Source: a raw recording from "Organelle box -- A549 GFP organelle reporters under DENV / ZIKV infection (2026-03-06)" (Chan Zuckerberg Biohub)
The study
Living A549 human lung adenocarcinoma cells, each well carrying one GFP-tagged organelle marker, were imaged in 3D on a spinning-disk confocal, uninfected or after adding Dengue or Zika virus. The collection lets organelle appearance and cell behaviour be compared between these conditions over time.

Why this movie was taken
It is one field of an uninfected control well (A5), one of 18 control fields with this marker (wells A5 and B5), beside 9 Dengue and 9 Zika fields. Left: GFP-tagged ATP1B3, a plasma membrane marker, as a maximum projection that may not span the whole cell depth, shown with gamma 0.7; the brightest parts can saturate. Right: label-free phase, one plane, reconstructed from brightfield. No channel reports infection, and no nuclear marker is shown. Scale 0.353 µm per pixel. Only 4 frames, at 0, 6, 12 and 18 h after the first; filming began a few hours after virus was added to the infected wells. Cells can move, divide or detach unseen between frames. Bleaching, drift and focus are uncorrected. Fields of one well may overlap and are not independent replicates.

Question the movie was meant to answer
Without virus, do the ATP1B3 signal, cell shape and cell coverage change over 18 h, and if so how?

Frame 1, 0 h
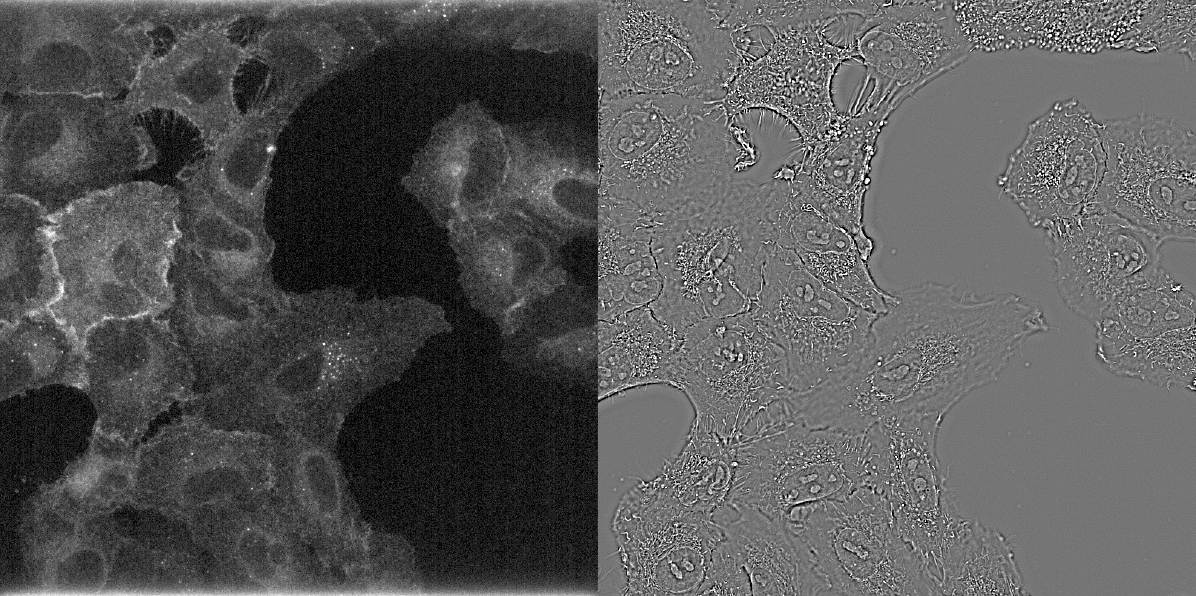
These A549 lung epithelial cells form an incomplete, well-attached sheet with room to spread; cells cover about 70% of the field. Their tagged protein, ATP1B3, is the β3 subunit of the Na⁺/K⁺-ATPase. In other work, β subunits pair with the catalytic α subunit in the ER, helping the pump fold and reach the surface, where it exports three Na⁺ for two K⁺ per ATP and so sustains membrane potential and cell volume. β subunits can also contribute to cell adhesion (PMC8192048).

ATP1B3 outlines the cells and covers their surfaces, leaving nuclei dim. It is strongest along the contacts of one especially bright cell, where apposed or folded membranes probably stack in the projection; its neighbours are dimmer, so tagged protein level varies between cells. Signal beside some nuclei and scattered puncta probably include ER–Golgi and endosomal or lysosomal pools.

Most cells are flat, with intact nuclei and prominent nucleoli. One cell in the upper left differs: it is compact and granular, phase shows no clear nuclear envelope or nucleoli in it, and ATP1B3-positive strands run from its concave edges across the small gaps around it. It has probably entered mitosis and pulled in its margins, leaving retraction fibres, though its chromosomes are not resolved. No cell is clearly dying. One cell extends a broad, thin protrusion into the large cell-free area. Without virus, the next 18 h will test whether migration and growth close these spaces and whether ATP1B3 stays at the surface, a baseline for the infected wells.

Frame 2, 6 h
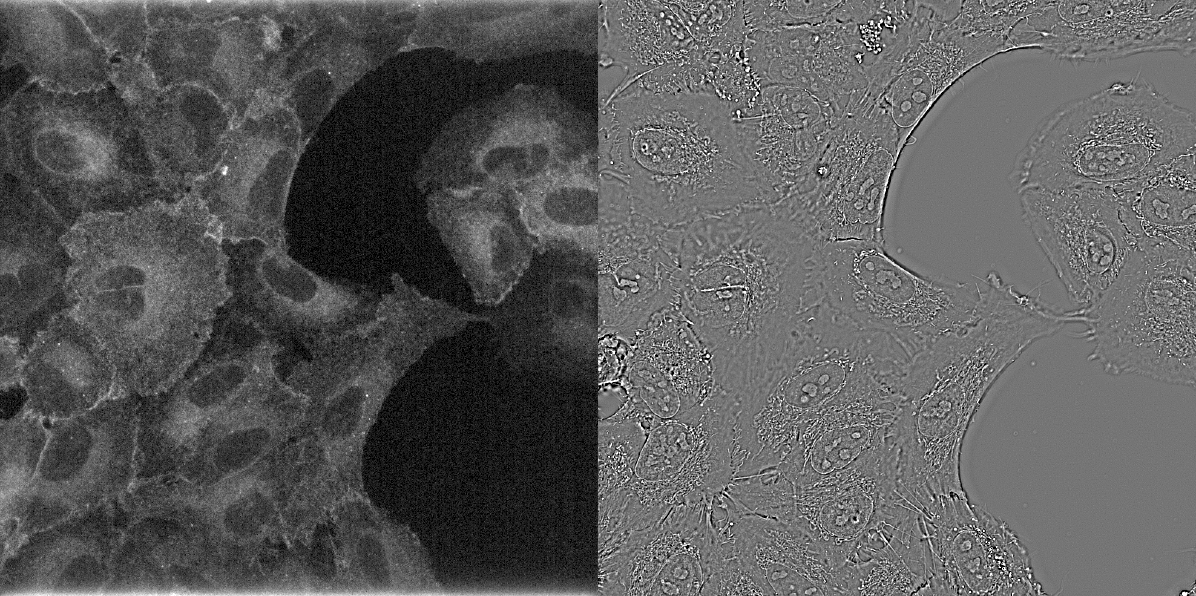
The sheet is closing its smaller spaces by spreading and rearranging, and cover rises from about 70% to 78% of the field. Cells now cover the upper-left gaps and most of the lower-left opening, while the large space remains. Where the compact cell stood, two flat cells with nucleoli share an ATP1B3 contact, probably its daughters respread over the gaps; in other work daughters respread along retraction fibres into the mother's footprint (PMC7614879). A protrusion from the sheet now meets the cell island opposite, dividing the large space in two. Its leading cell has probably crawled by actin-driven protrusion and adhesion. The smooth concave margins suggest contractile tension, perhaps carried by actin cables, though no actin is labelled.

What is probably the same bright cell has spread broadly, its ruffled edge seeming to overlap its neighbours. Its ATP1B3 border is about a third less intense while mean signal over the covered area has not fallen, which fits membrane unstacking as the cell flattens better than bleaching. A straight ATP1B3 line crosses its nuclear region but stops at the nuclear margins instead of running on through the cytoplasm. A fold in or between nuclei or lobes therefore fits better than a boundary between daughters.

Beside what is left of the lower-left opening, a cell cut by the field border is rounded, refractile and vacuolated, either dying or rounding to divide. ATP1B3 still marks surfaces and contacts, with perinuclear pools in several cells, so no general loss from the surface is evident.

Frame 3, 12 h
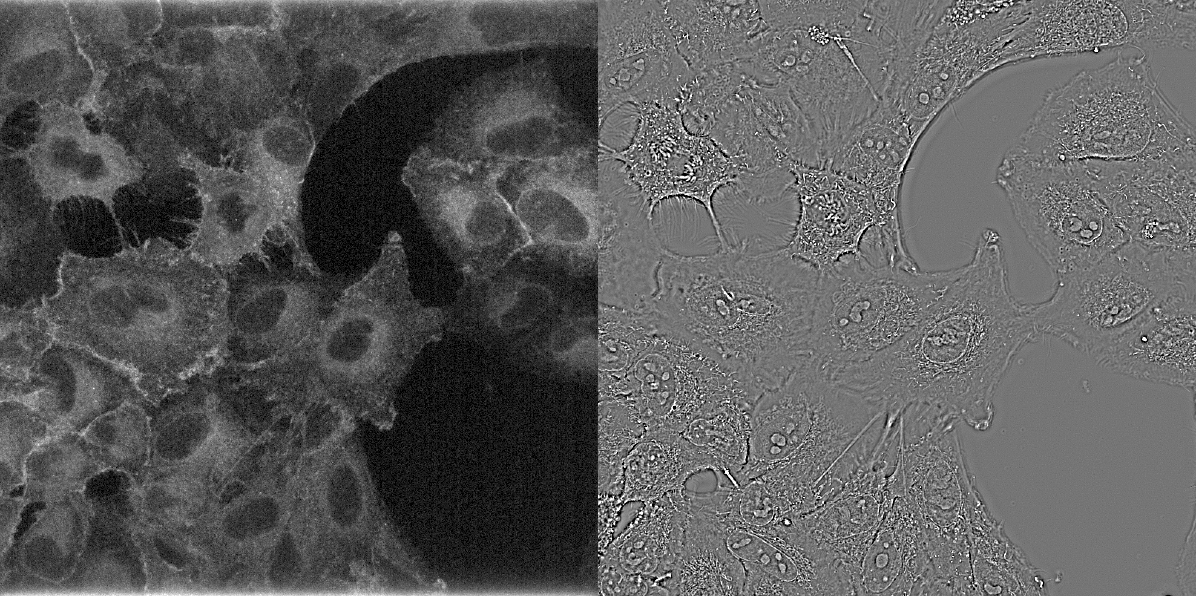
Cells in the sheet are dividing, and as they pull in they reopen gaps in its interior while the bridge to the island broadens. Two upper-left cells have become compact, granular and spiky beside spaces covered at 6 h. Both have lost the nuclear envelope and nucleoli that phase shows in their neighbours. In one, two sets of finger-like chromosomes are separating, which is anaphase; in the other, chromosomes form a single irregular plate, as in prometaphase or metaphase. ATP1B3 is excluded from these chromosome masses but still covers the cells and the thin strands crossing the spaces, which are retraction fibres. In other work, focal adhesions come apart at mitotic entry, letting the margins retract while such fibres keep the cell anchored (PMC9106588). These cells divide only partly rounded. Without virus, such mitotic gaps are ordinary variation that infected wells must be judged against.

Spreading elsewhere slightly outweighs these gaps, so cover still edges up to about 80%. At the bridge, a broad cell with blunt protrusions now occupies the former thin link, and the upper space has narrowed by about a third, to a crescent.

The bright cell's internal line has shortened to a stub in the notch between its two nuclei, or nuclear lobes, which share one cytoplasm. This favours a fold over a daughter boundary. ATP1B3 stays at surfaces, with strong signal at ruffled edges and contacts.

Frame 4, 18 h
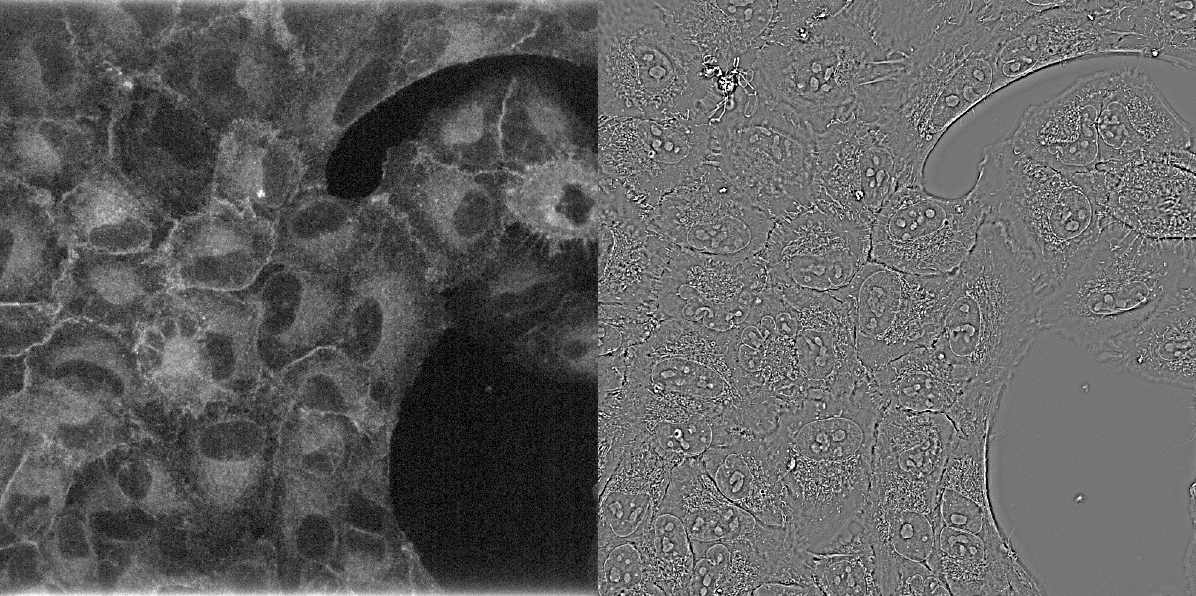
The sheet becomes more continuous and tightly packed: the gaps beside the two dividing cells have closed, and cover reaches about 86%. Those cells can no longer be identified; they have probably finished mitosis, their daughters respreading into the gaps. More, smaller cells fill the sheet: roughly 40 nuclei are visible, against about 33 at 12 h, fitting proliferation with some inward migration. In the island, two nuclei separated by an ATP1B3 contact occupy what looked like one cell's place, each with its perinuclear pool on the side away from the contact, a probable daughter pair. Beside them another cell is compact and spiky, with retraction fibres, no nuclear envelope and an irregular chromosome mass that excludes ATP1B3. It is in mitosis, probably prometaphase or metaphase, so division continues.

Several cells now connect sheet and island, shrinking the crescent to a pocket of under 1,000 µm². The larger space hardly narrows, its smooth edge fitting tension-bearing cells.

ATP1B3 still marks contacts, and compact pools beside indented nuclei are probably ER–Golgi. One bright cell has several rounded, ATP1B3-rimmed compartments; phase shows nucleoli inside them, so they are nuclear lobes or small separate nuclei rather than vacuoles. They ring an intense pool, probably the Golgi and centrosome region. Nuclear lobulation can follow faulty nuclear reassembly after mitosis (PMC4350100), but the cause here is unseen.

Over 18 h without virus, coverage rose non-uniformly and packing tightened, with no clear loss of surface ATP1B3 or widespread death.

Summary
A549 epithelial cells spread, divide and pack together, while Na⁺/K⁺-ATPase, which in other work sustains ion gradients and cell volume, includes the tagged β3 subunit ATP1B3 at their surfaces. At 0 h the cells form an incomplete sheet with one cell reaching into a large open space and one compact, probably mitotic cell beside small gaps. By 6 h these gaps have closed and a thin link joins the sheet to the island, splitting the space. At 12 h two upper-left cells are in mitosis, one in anaphase and one with a chromosome plate; they have pulled in, and ATP1B3-positive retraction fibres cross the reopened gaps, while a broad cell occupies the bridge. By 18 h these gaps are closed, several cells form the bridge, the upper space is a pocket, and another mitotic cell is present in the island. Visible nuclei rise from roughly 25 to roughly 40, probably mostly by division, with some migration. ATP1B3 stays at surfaces and contacts throughout, with perinuclear pools that are probably ER–Golgi. Crawling, mitotic retraction and respreading would explain the remodelling.

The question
This movie answers it partly. Coverage rises at every step, from about 70% to 78%, 80% and 86% of the field, with local gaps beside dividing cells at 12 h; after the bridge forms, the lower space narrows only slightly. Shape changes from broad, flat cells to smaller, packed ones: area per nucleus falls by roughly a third. Compact, spiky forms are mitotic at 12 and 18 h and probably at 0 h. ATP1B3 remains at the surface in all four frames. Its mean signal over the covered area rises by about 20%; three other control fields rise by roughly 7–20%, so there is no sign of net loss or dominant bleaching. Whether the rise is more protein or taller, crowded cells is unresolved. Strong borders belong mainly to one bright cell at 0 h and are shared among more cells by 18 h. Six-hour gaps hide most of each division, and one field cannot represent all controls.

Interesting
1. One bright cell has two nuclei or lobes at 6 and 12 h, and a bright cell nearby has several small nuclear lobes, each with nucleoli, around an intense ATP1B3 pool at 18 h. This could mean failed cytokinesis or faulty nuclear reassembly, or two unrelated cells. Confidence is high that the compartments are nuclear, low for their origin. A DNA and lamin label with 10-minute imaging would test it.

2. ATP1B3 contact lines seem shared by more cells at 18 h, but the share of cell area occupied by strong lines shows no steady rise (about 0.6–1.1% in all frames). Crowding may simply add contacts, or β subunits may accumulate at maturing adhesions. Confidence is low for both pattern and cause. Full z-stacks with E-cadherin and a general membrane dye, across seeding densities, would separate these.

3. Mitotic cells stay partly spread and open gaps in the sheet that are gone by the next frame. Reduced adhesion at mitotic entry or cortical contraction could pull the margins in; confidence is high for mitosis, low for the mechanism. Such gaps could be mistaken for virus-induced retraction in infected wells. Frequent imaging with DNA and adhesion labels, with and without myosin inhibition, would distinguish the causes.

